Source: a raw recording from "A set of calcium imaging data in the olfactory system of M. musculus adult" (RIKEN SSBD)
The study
In vivo two-photon GCaMP imaging in the adult mouse olfactory system (sensory neurons, their axon terminals in glomeruli, and mitral/tufted cells), made to compare activity during nasal airflow and during odors at several dilutions.

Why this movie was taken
It is trial 1 at airflow rate 100 (probably mL/min) in field posterior2 of the olfactory bulb; the same field was also recorded at rates 50 and 200, with repeats. It shows mitral/tufted cell dendrites in glomeruli; GCaMP (variant and mouse line not given) brightens when calcium rises. Both panels show the same 509 x 509 µm field, 1.99 µm per pixel. Left: fluorescence in gray, fixed contrast. Right: dF/F against the mean of 0-9 s: black no change, red +30%, yellow +80%, white +150% or more, blue -25%, cyan -50%. 104 frames, 0.429 s apart, 0.0 to 44.2 s of a 45 s recording, 3-frame running mean. Airflow times are not recorded; onset near 13 s is only inferred from other trials, offset unknown. No motion or bleaching correction; single sniffs are not resolved and flicker may be aliasing.

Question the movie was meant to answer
Does calcium in mitral/tufted dendrites change during nasal airflow without added odor, and if so where, when and in which direction?

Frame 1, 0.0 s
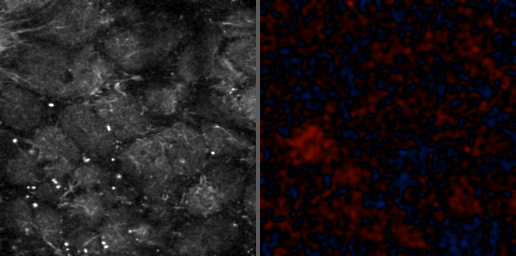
Mitral and tufted cells, the output neurons of the olfactory bulb, send apical dendrites into glomeruli, and their branched tufts fill the rounded patches of GCaMP-labelled neuropil seen here, mostly about 60-150 µm across. Thicker processes run between some patches and fine branches spread within them, while the dimmer gaps probably hold periglomerular cells, glia and vessels. From other work, each glomerulus collects axons from sensory neurons expressing one odorant receptor. Their glutamate excites the tufts, and local interneurons restrain both the sensory terminals and the output cells. Rodent sensory neurons also carry mechanical signals to the bulb (PMC12506969), so airflow alone could drive certain glomeruli, while inhibition or reduced ongoing input could lower calcium in others. The experiment tests this without added odor.

The network is now in its baseline period, presumably before the airflow step. Most tufts sit within a few percent of their own 0-9 s average. One glomerulus on the left stands out: its calcium is weakly raised, by roughly 10%, across most of its tuft area, and a few lower-field tufts are raised by 5-7%. Because the reference includes this moment, that suggests ongoing activity, perhaps breathing-linked or spontaneous. The compact brightest spots show no matching calcium change, and their identity is uncertain.

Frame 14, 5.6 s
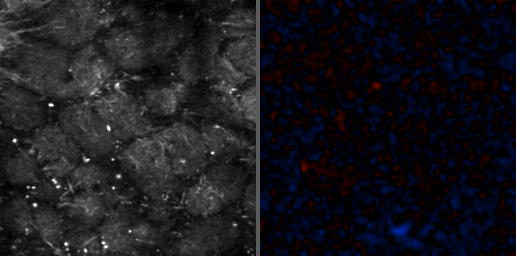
Individual glomeruli fluctuate on their own schedules before the presumed airflow step, while most of the network stays near baseline. The tuft region that began with raised calcium loses that rise within about a second and dips about 5% below its average by 1.7 s. It recovers, and by 3.9-4.7 s calcium is again raised by up to 10%, strongest in a small tuft at its lower margin that is probably a separate glomerulus, before largely subsiding now. The opening elevation was therefore one phase of a fluctuation, not a sustained state.

A small glomerulus farther down runs out of step: raised by about 10% until 3 s, it is now roughly 10-15% below its mean, and its tuft is visibly dimmer. Such local, opposite timing argues against a shared shift in arousal or whole-field movement, and the tissue barely moves, though aliased breathing rhythms remain possible. Probably each tuft group follows its own sensory input or spontaneous bursting, which in other work is synchronised within a glomerulus by gap junctions and shared glutamate.

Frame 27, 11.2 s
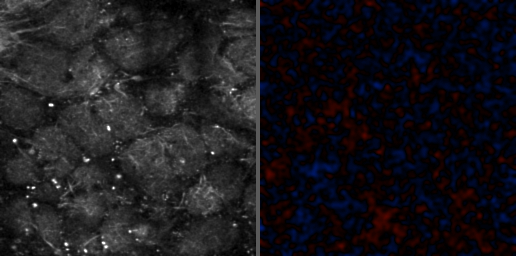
The glomeruli keep fluctuating locally before the presumed airflow step, with no lasting shift across the network. The small glomerulus that was depressed stays low through 7.3 s, then its tuft calcium returns to about average by 8.6 s. By 11.2 s calcium is weakly raised mostly in the neuropil beside it. Its dip therefore lasted at least about 2 s, longer than a single breath would normally take, which suggests a slow pause in input, local inhibition or aliased breathing.

The left-hand tuft reverses faster, from below average at 8.6 s to modestly raised at 9.4 s, fading by 11.2 s. The neuropil just below it is weakly low at 10.3-11.2 s, so these are probably separate glomeruli with separate drive. Interglomerular inhibition could contribute, but one such pairing cannot show it.

All these changes are small and reverse within seconds. Any airflow response must stand out from this background by size, duration or shared timing.

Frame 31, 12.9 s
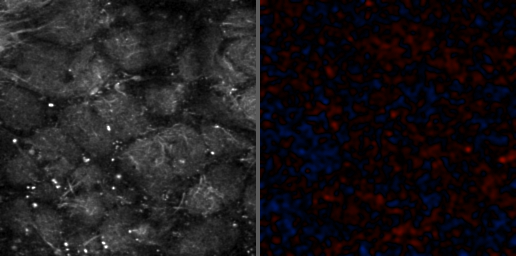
The glomerular network still shows only small local fluctuations as the presumed airflow onset nears, with no clear recruitment of tufts. In the lower middle of the field, the formerly depressed small glomerulus itself rises to about 10% above its mean at 11.6-12.4 s, and adjoining neuropil rises by nearly as much at 12.0 s. The neighbours fade by 12.9 s while the small glomerulus stays slightly raised. The rise crosses more than one tuft region, so neighbouring glomeruli may share brief input, though a breathing-linked signal could also link them.

On the left, the low neuropil stays about 5% below average through 12.9 s. The neuropil just above it, slightly raised at 11.6-12.0 s, joins the dip by 12.9 s. This change from opposite to shared direction weakens the case for steady mutual inhibition; reduced input to both is possible.

A faint, diffuse rise of a few percent appears in the upper glomeruli at 12.9 s, but it is no larger than earlier fluctuations and cannot yet be attributed to airflow.

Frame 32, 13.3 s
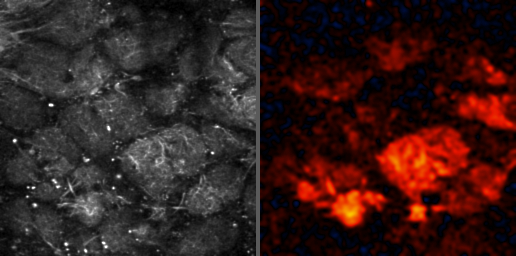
Airflow has probably reached the nose: several glomeruli are recruited together within about one frame, the first event to clearly exceed the earlier fluctuations. Calcium is up by roughly 60% in a lower-left tuft, by about 50% in a small patch below the large central tuft region, by 25-35% across that region, and by about 25% in a tuft at the right edge. Their dendrites also brighten in the raw fluorescence while the compact bright spots stay put, so tissue movement is an unlikely cause.

Lower glomeruli have risen most and upper ones hardly at all, but this cannot be read as selectivity or as a travelling wave. The rise grades smoothly from top to bottom even inside single glomeruli, as expected if the laser, scanning line by line, reached the lower field after a shared onset and the upper field before it. Near-simultaneous onset at separated sites suggests parallel sensory drive rather than spread through the bulb. Mechanosensitive sensory neurons could supply this glutamate input; trace odor in the air or a changed sniff could too.

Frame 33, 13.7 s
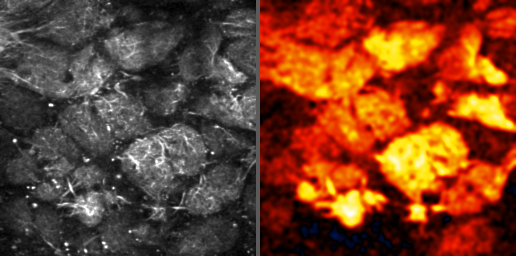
The airflow-timed response, if that is its cause, now becomes broad: one frame after the first rise, nearly every glomerulus in the field has joined. The upper-middle tuft goes from a weak rise to about 70%, with parts near 100%, and the large upper-left glomeruli and two tufts above the central region reach about 50-60%. The first responders keep climbing, the lower-left tuft to nearly 130%, and both halves of the central region are now strongly active. So much of the apparent selectivity at 13.3 s was a matter of when each glomerulus was sampled.

The upper-middle tuft nearly matches the central one after starting far lower. Its lag is less than one frame, which the time taken to scan the field can account for, so it gives no evidence that these glomeruli were recruited later. A shared arrival of sensory input at all of them fits. Boundaries stay sharp, and a left-edge glomerulus and parts of the lower field remain near baseline, arguing against diffuse spread. A weak dip below the lower-left tuft is too small to call inhibition.

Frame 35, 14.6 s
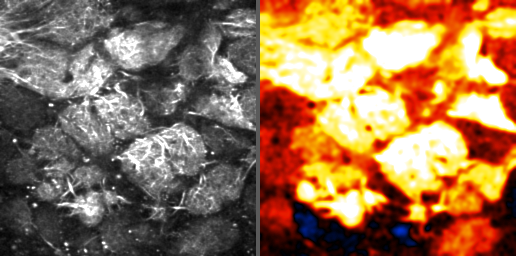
The output-cell network is now strongly driven, and the rise has continued for over a second, unlike the brief earlier fluctuations. The central, upper-middle and right-edge tufts and much of the upper-left group now approach or exceed 150%, with raw dendritic fluorescence brighter too; the scale saturates there, hiding any ranking. The pair above the central region nearly catches up at about 130%. Sustained sensory glutamate, amplified by external tufted cells, could explain this, while slow GCaMP decay helps calcium signals accumulate.

The response remains graded: the left-edge glomerulus and the neuropil right of the central tuft rise only about 15-20%. The small patch below the central tuft peaks near 14.2 s, then slips back as its neighbours hold or climb, perhaps adapting or being inhibited.

Two depressed patches have now formed, about 10-15% below baseline on average. One is the small glomerulus that fluctuated before onset; the other is a tuft just beside the strong lower-left responder. Their tufts dim in place while neighbours brighten, so tissue movement is an unlikely cause. Interglomerular inhibition is plausible, but so is reduced ongoing input: in odor imaging, suppressed mitral/tufted calcium nearly always came with reduced glutamate (PMC8059884).

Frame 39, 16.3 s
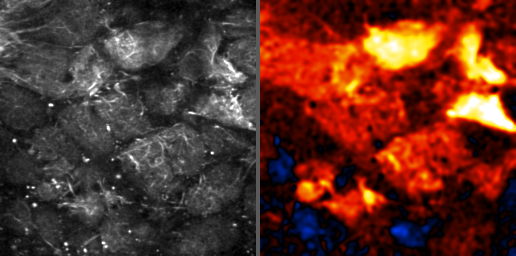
The network has passed from recruitment to decay, and glomeruli now separate by how long they stay active. Many tufts begin to fall by 15.0 s and then drop quickly: the central tuft, the pair above it and the upper-left group reach about 20-45% by 16.3 s, and the raw dendrites dim with them. The right-edge tuft stays near 140%, while the upper-middle and upper-right tufts remain around 110-130%. Central and right-edge tufts started together, so onset does not predict duration. Longer sensory drive probably sustains some glomeruli, though higher peaks hidden by saturation would also decay later.

The two depressed patches persist at about 10% and 17% below baseline. A left-side glomerulus goes from a rise of about 25% to nearly 10% below baseline, and neuropil between the lower-left tufts, strongly active at 14.6 s, dips slightly below its mean. Slow GCaMP decay alone cannot undershoot, so delayed inhibition or reduced ongoing input is likely. Sensory adaptation, presynaptic inhibition or the end of airflow could explain the general decline.

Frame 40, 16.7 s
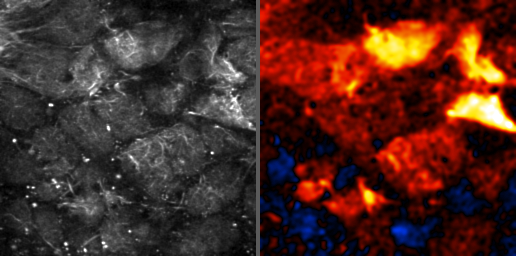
The output-cell network is still switching off, with each glomerulus falling at its own rate. The pair above the central region drops fastest, from about 20-25% to 7-15% above baseline in one frame, so it is among the first strong responders to finish. The central tuft, only slightly higher at 16.3 s, falls proportionally less and stays near 20-30%. Because these two began this step at similar levels, indicator decay from a higher peak does not easily explain the difference; weak residual sensory drive to the central tuft could. The longer responders have also begun to yield: the upper-middle tuft falls from about 110% to 85%, and the right-edge tuft leaves saturation, at about 120-125%.

Within the upper-left group, one thick process is still near 80% as the surrounding neuropil dims to about 30%, perhaps a more active dendrite or one less diluted by unlabelled tissue.

Weak dips now extend into left-side neuropil and a lower-right glomerulus below the central tuft. Delayed inhibition or reduced ongoing input fits, but these new dips, about 5-8%, are only just clear of baseline fluctuation.

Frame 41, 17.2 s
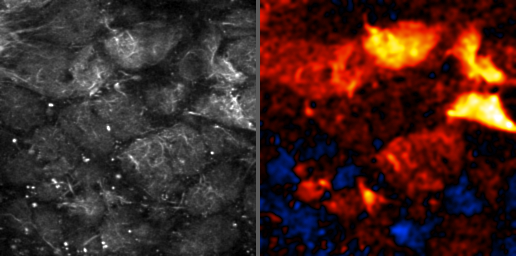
The output cells keep switching off, and the longest-lasting responses are yielding too. The right-edge tuft falls to about 110%, with only its core near 140%, so its drive is probably weakening. The upper-middle and upper-right tufts slip to about 70-90%. The pair above the central region is now within a few percent of baseline, while the central tuft falls slowly to about 15-20%, with one thick process inside it staying higher, near 50%. The thick process in the upper-left group drops from about 80% to roughly 60%, following the neuropil around it.

The dip in the lower-right glomerulus deepens in the same place, to about 8% below baseline, as does the one between the lower-left tufts. This makes noise less likely, though the running mean links neighbouring frames. Calcium here falls below baseline while the strongly driven pair has so far only returned to it, so suppression is local. Lateral inhibition or loss of ongoing sensory input could explain it.

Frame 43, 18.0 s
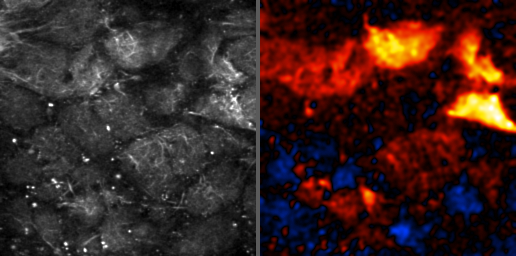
The output cells now split more clearly into transient and sustained responders. The central tuft has lost roughly a third of its signal since 17.2 s, falling to about 10-15% above baseline, and the thick process inside it fades too. The pair above it settles at baseline with only noise-sized specks below. The upper-middle tuft, by contrast, stays near 70%, the right-edge tuft levels off just above 100%, and the upper-right tuft slips to about 60-70%. Indicator decay at the central tuft's rate would have cut these signals visibly, so persistent calcium entry probably sustains them, which weakens the hidden-high-peak explanation I raised at 16.3 s. Continued sensory glutamate, or recurrent excitation within each glomerulus, could supply it. The right-edge tuft's weakening has largely stalled.

The depressed glomeruli now diverge. The small glomerulus, the lower-right one and the neuropil between the lower-left tufts stay about 10-20% low, while the tuft beside the lower-left responder recovers from about 10% below to nearly baseline. Suppression therefore coexists with ongoing excitation, consistent with lateral inhibition, though lost sensory input remains possible, and it can lift in one glomerulus while strong responders are still active.

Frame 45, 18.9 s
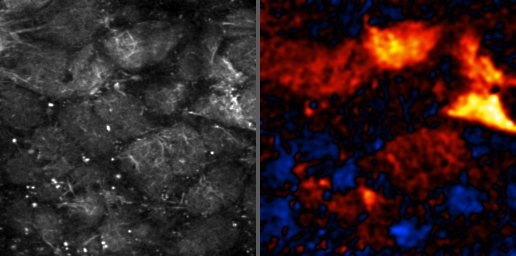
The sustained responders are now slowly giving way, so the transient/sustained split I drew at 18.0 s is better seen as a range of decay rates. The upper-middle tuft slips from nearly 70% to about 55%, and the upper-right tuft weakens by a similar amount. The right-edge tuft falls least in proportion, to about 95%. The upper-left group eases from about 22% to 16%, and its thick process fades towards the surrounding neuropil, so calcium there is becoming more even.

The central tuft behaves differently: after its fast drop it barely changes, holding near 10-15%. Indicator decay alone should have carried it further down, so weak ongoing input probably supports this plateau. Sensory drive therefore seems to be declining on a different schedule in each glomerulus, through adaptation or presynaptic inhibition.

Most depressed glomeruli persist, the small one lowest at about 20% below its mean. The tuft beside the lower-left responder has instead climbed just above its baseline average. Suppression has not lifted elsewhere as excitation wanes, so its release is glomerulus-specific.

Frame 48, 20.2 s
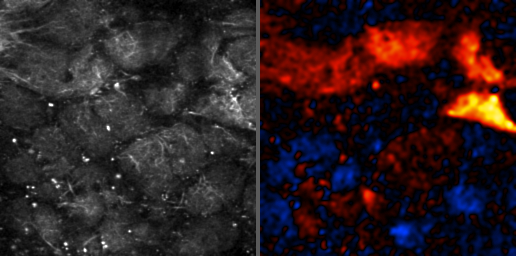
The output cells continue to switch off on separate schedules, and the longer responders now yield clearly. The upper-middle tuft falls from about 55% to roughly 35% by 19.7 s, then levels off. The upper-right tuft falls similarly, then part of it turns slightly upward by 20.2 s. The right-edge tuft drops to about 75% and remains the strongest, so calcium entry there probably continues.

The central tuft slips to about 5%, so the plateau I described at 18.9 s was only a brief pause. The upper-left group dips to about 14% at 19.3 s, then edges back to 17% at 20.2 s. Decay alone cannot produce such recoveries, so modest renewed input is plausible, perhaps breathing-linked, though they are close to earlier fluctuations.

Weak depression of about 5-7% spreads through left-side neuropil. Waning sensory input or lingering inhibition could explain it. The tuft beside the lower-left responder, once depressed itself, goes the other way, rising to about 10% above baseline while most other glomeruli fall. That suggests separate drive or a rebound from its earlier suppression.

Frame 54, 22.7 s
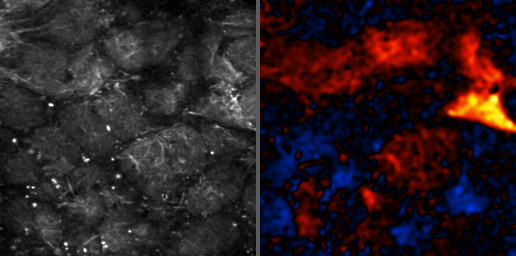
Several output-cell groups briefly reverse their decline, so sensory input was probably renewed partway through the switch-off. The upper-middle tuft climbs from about 33% to 45% by 21.0 s, the right-edge tuft from about 75% to nearly 90% by 21.5 s, and the upper-right tufts and a bright dendritic arm on the central side of the early lower-left responder also strengthen. The central tuft more than doubles, from about 4% to 10%. Indicator decay cannot produce these rises, and their shared timing suggests a common drive such as a breath or sniff, perhaps aliased.

The rebound is selective: the upper-left group barely gains and the pair above the central tuft drifts weakly below baseline. It also ends unevenly. The upper-middle tuft falls to about 23% by 22.7 s, while the central tuft eases only to 6-9%, with a thick process at its edge still higher. The once-depressed tuft beside the lower-left responder holds near 15%, hardly following either swing.

The lower-right glomerulus stays about 13% below baseline throughout, while the small depressed glomerulus recovers partly, from about 22% below to 13%. Suppression is thus lifting at different rates.

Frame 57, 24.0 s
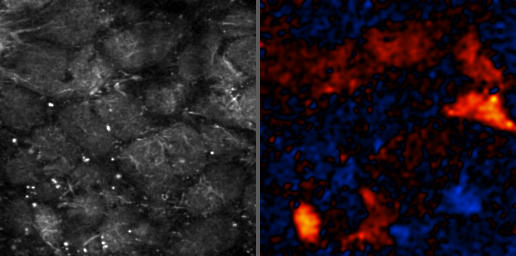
Two lower-field glomerular regions are now driven while the rest of the network winds down, so the output cells no longer share one trend. The once-depressed tuft beside the early lower-left responder climbs from roughly 15% to 55% above baseline, mostly after 23.2 s, and its dendrites brighten in the raw fluorescence while nearby compact spots stay put. The dendritic arm on the central side of the lower-left responder holds near 25% as a weaker rise of about 10-20% fills the neuropil beneath it. Renewed local input, rebound from suppression or spontaneous bursting could explain this. So could a response to airflow ending, but its timing is unknown.

The right-edge tuft drops from nearly 70% to under 40%, the upper-middle tuft from 23% to about 12%, and the central tuft to a few percent, mainly in the last two frames, so their sensory drive is probably weakening together.

The depressed glomerulus at the left edge, beside the rising tuft, returns towards baseline, hinting at shared excitation or lifted inhibition there. The lower-right glomerulus remains about 14% low, so any release is local.

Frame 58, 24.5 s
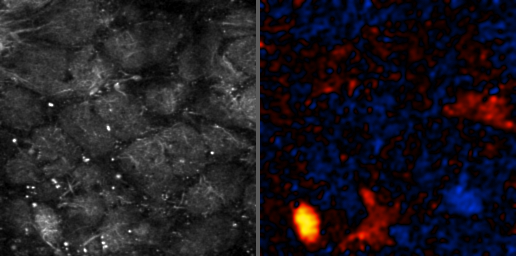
The longest-lasting output-cell responses now collapse together, so a shared drive has probably been withdrawn. Within one frame the right-edge tuft falls from about 37% to 12% above baseline, and the upper-middle and upper-right tufts drop from roughly 12-20% to near baseline. After seconds of separate decay rates, this joint steep fall suits the end of airflow or of an inhaled pulse better than adaptation within each glomerulus, but neither time is recorded. Indicator clearance probably now limits the decline.

The late lower-left tuft goes the other way, reaching about 85% with brighter raw dendrites, while the neuropil below the central side holds near 15%. Opposite changes in one frame argue against a whole-field focal shift. The rising tuft probably has separate input, is released from inhibition, or responds to airflow offset. The lower-right glomerulus stays about 15% depressed, so losing its neighbours' activity has not yet restored its calcium.

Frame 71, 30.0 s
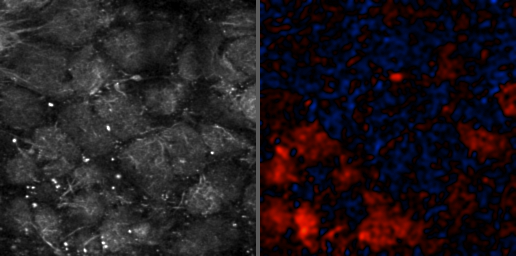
The network has moved into a slow late phase: the strong responders are quiet, while glomeruli that were weak or depressed during the main response become active. On the left side, rises of about 10% appear by 25.3 s, soon after the joint collapse, and reach about 15% by 28.3-29.2 s. A small glomerulus at the far right edge, distinct from the sustained right-edge tuft, climbs faster, to about 30% by 25.7 s, then fades over several seconds. Rebound from inhibition, renewed sensory input or a delayed offset response could explain this.

The late lower-left tuft peaks near 100% at 24.9-25.3 s, then declines over more than 4 s to about 27%. That is much slower than the right-edge collapse, so fading input probably prolongs it. The active neuropil in the lower middle broadens as the dendritic arm above it weakens, because the small glomerulus that was suppressed throughout the main response rises to about 15% above its mean.

The lower-right glomerulus recovers gradually to about baseline by 29-30 s. Suppression there therefore lifted after its neighbours quietened, consistent with lingering inhibition but also with returning input. Upper glomeruli drift a few percent below baseline, where bleaching may contribute.

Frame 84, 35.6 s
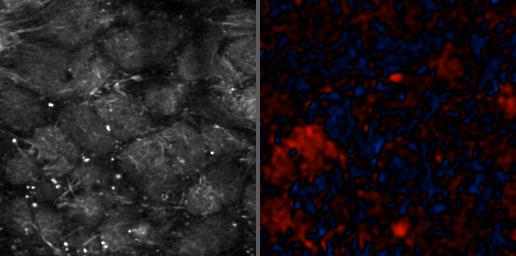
The output-cell network is returning to local, out-of-step fluctuations much like those before the presumed airflow step. The upper left-side tuft, at about 10% at 30.0 s, falls almost to baseline by 32.2-32.6 s. Calcium then rises again within the same sharp boundary to about 20% at 34.8-35.2 s, with slightly brighter raw dendrites, and begins to ease. A single rebound from inhibition would not produce this second rise, so renewed sensory input or spontaneous bursting is more likely. Its left-edge neighbour declines gradually and barely joins in, so the drive is probably glomerulus-specific.

The late lower-left tuft and the broad lower-middle region fade further, as does a glomerulus below the right-edge tuft. Within that broad region, the small glomerulus that had been suppressed instead strengthens to about 20%, so it now varies independently of its neighbours.

The upper glomeruli drift back towards baseline. Bleaching does not reverse, so it cannot alone explain their earlier dip; reduced ongoing input or a slight focal shift fits better.

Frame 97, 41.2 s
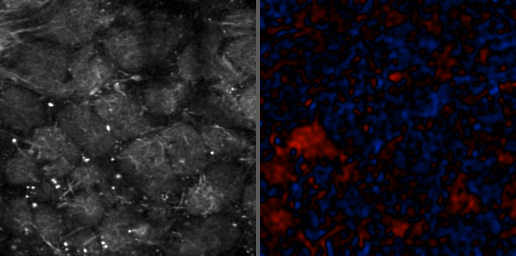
The output cells stay in local, out-of-step fluctuation, and the upper left-side tuft now cycles repeatedly. Its calcium falls from about 15% to near baseline by 36.5 s, partly returns at 37.3-37.8 s, weakens, then climbs to about 15% by 40.3 s within the same boundary. Recurrent sensory input or spontaneous bursting fits this better than a lingering airflow response, though peaks roughly 2.5-3 s apart could also be aliased breathing.

Its left-edge neighbour outlasts the 36.5 s drop but joins the rise at 39.5 s, so their drive is not as separate as I suggested at 35.6 s. The broad lower-middle region also rises then, by about 5-10%, but falls back by 40.3 s, leaving mostly its small glomerulus. A shared input may therefore reach several glomeruli, which sustain it differently.

The far-right glomerulus that became active after the collapse fades to baseline. The once-depressed lower-right glomerulus is weakly raised, by roughly 5-8%, so it is no longer suppressed; late rebound or fresh input is possible.

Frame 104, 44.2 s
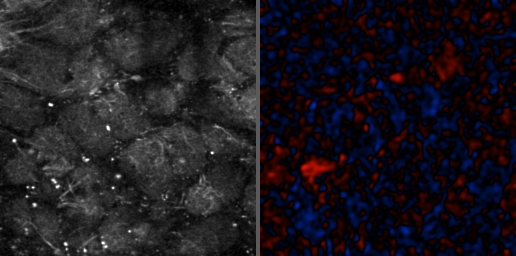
The output cells end the recording in local fluctuation, with activity passing from one tuft to its neighbour. The upper left-side tuft holds near 15% until 42.1 s, then declines to baseline by 43.8 s. The small tuft directly below it, at or slightly under its mean until 42.9 s, rises from 43.3 s to nearly 20%, and its dendrites brighten in the raw fluorescence. Separate sensory drive or spontaneous bursting could explain this handover; release from lateral inhibition is possible, but one sequence cannot show it.

The early lower-left responder and its dendritic arm rise by about 10% at 41.6-42.1 s, then fade by 42.9 s. The small lower-middle glomerulus follows slightly later, from about 15% above its mean at 42.5 s to several percent below it by 43.8 s. Their near-shared timing suggests a common input ending, perhaps a breath.

Across this trial, the coordinated rise near 13 s, the accompanying dips and the late lower-left rise near 24 s clearly exceed such background. Airflow probably caused the first two, but that needs the recorded onset and the repeat trials.

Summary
Mitral and tufted cell dendrites gather sensory input in glomeruli, where local interneurons can restrain it. From 0 to 12.9 s, individual glomeruli fluctuated out of step by about 5-15%. At 13.3 s calcium began to rise across the field, and by 14.6 s it approached or exceeded 150% in the central, upper-middle and right-edge tufts. Lower glomeruli appeared to lead, but that gradient continues inside single glomeruli and probably reflects line-by-line scanning, so no recruitment order can be read. Parallel sensory drive fits.

After about 15 s, glomeruli switched off on separate schedules. The central tuft was nearly quiet by 18.0 s, while the right-edge tuft stayed active until a joint collapse at 24.0-24.5 s, and some rebounded around 21 s. Other glomeruli dipped below baseline; the lower-right one recovered by about 29 s. A lower-left tuft, depressed at 14.6-17 s, crossed baseline near 18.6 s and surged from 23.6 s to nearly 100% at 24.9 s, followed by left-side and far-right neighbours. Local fluctuations continued to 44.2 s.

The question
Yes for timing, place and direction, less so for cause. Rises occupy most of the field from 13.3 s, strongest in the central, upper-middle, right-edge and one lower-left glomerulus, and last from a few seconds to about 11 s. Dips of roughly 10-20% on the displayed scale, which understates true fractional change, appear from 14.6 s in lower and left-side glomeruli. Tissue shifts by less than 1 µm, so movement does not explain the main rise.

Two repeats at rate 100 and one each at 50 and 200 begin in the same frame, 13.3 s, with closely similar maps. This ties the response to a timed stimulus rather than spontaneous sniffing. Airflow is the likely one, but valve times are not recorded, and trace odor or air-evoked sniffing remain possible.

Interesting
1. The lower-right glomerulus was excited at 13.7 s, then lay 5-15% below baseline from about 16.7 s to 29 s, and dipped similarly in the repeats. Delayed inhibition is possible, but in odor imaging suppressed mitral/tufted calcium nearly always came with reduced glutamate (PMC8059884), so loss of ongoing input is at least as likely. Imaging glutamate and calcium together, with local GABA receptor block, could separate these.

2. The late lower-left tuft surges at about 23.6-24.9 s in all five trials examined, so it is a stimulus-locked late response, probably to airflow offset, rather than a spontaneous burst. At rate 50 it surges although the sustained responders had nearly finished by 18 s, which argues against simple release when they fall silent. Varying airflow duration with logged valve times would test it.

3. Response duration differed strongly between the central and right-edge tufts despite near-simultaneous onset. Both repeats at 100 show the same difference, but in the trial at 50 the right-edge tuft fell to about 20% by 18 s, and at 200 the central tuft lasted longer. Duration therefore seems specific to the glomerulus and probably grows with flow; receptor-specific adaptation or intraglomerular circuitry could set it. More trials per rate, with respiration recorded, are needed.

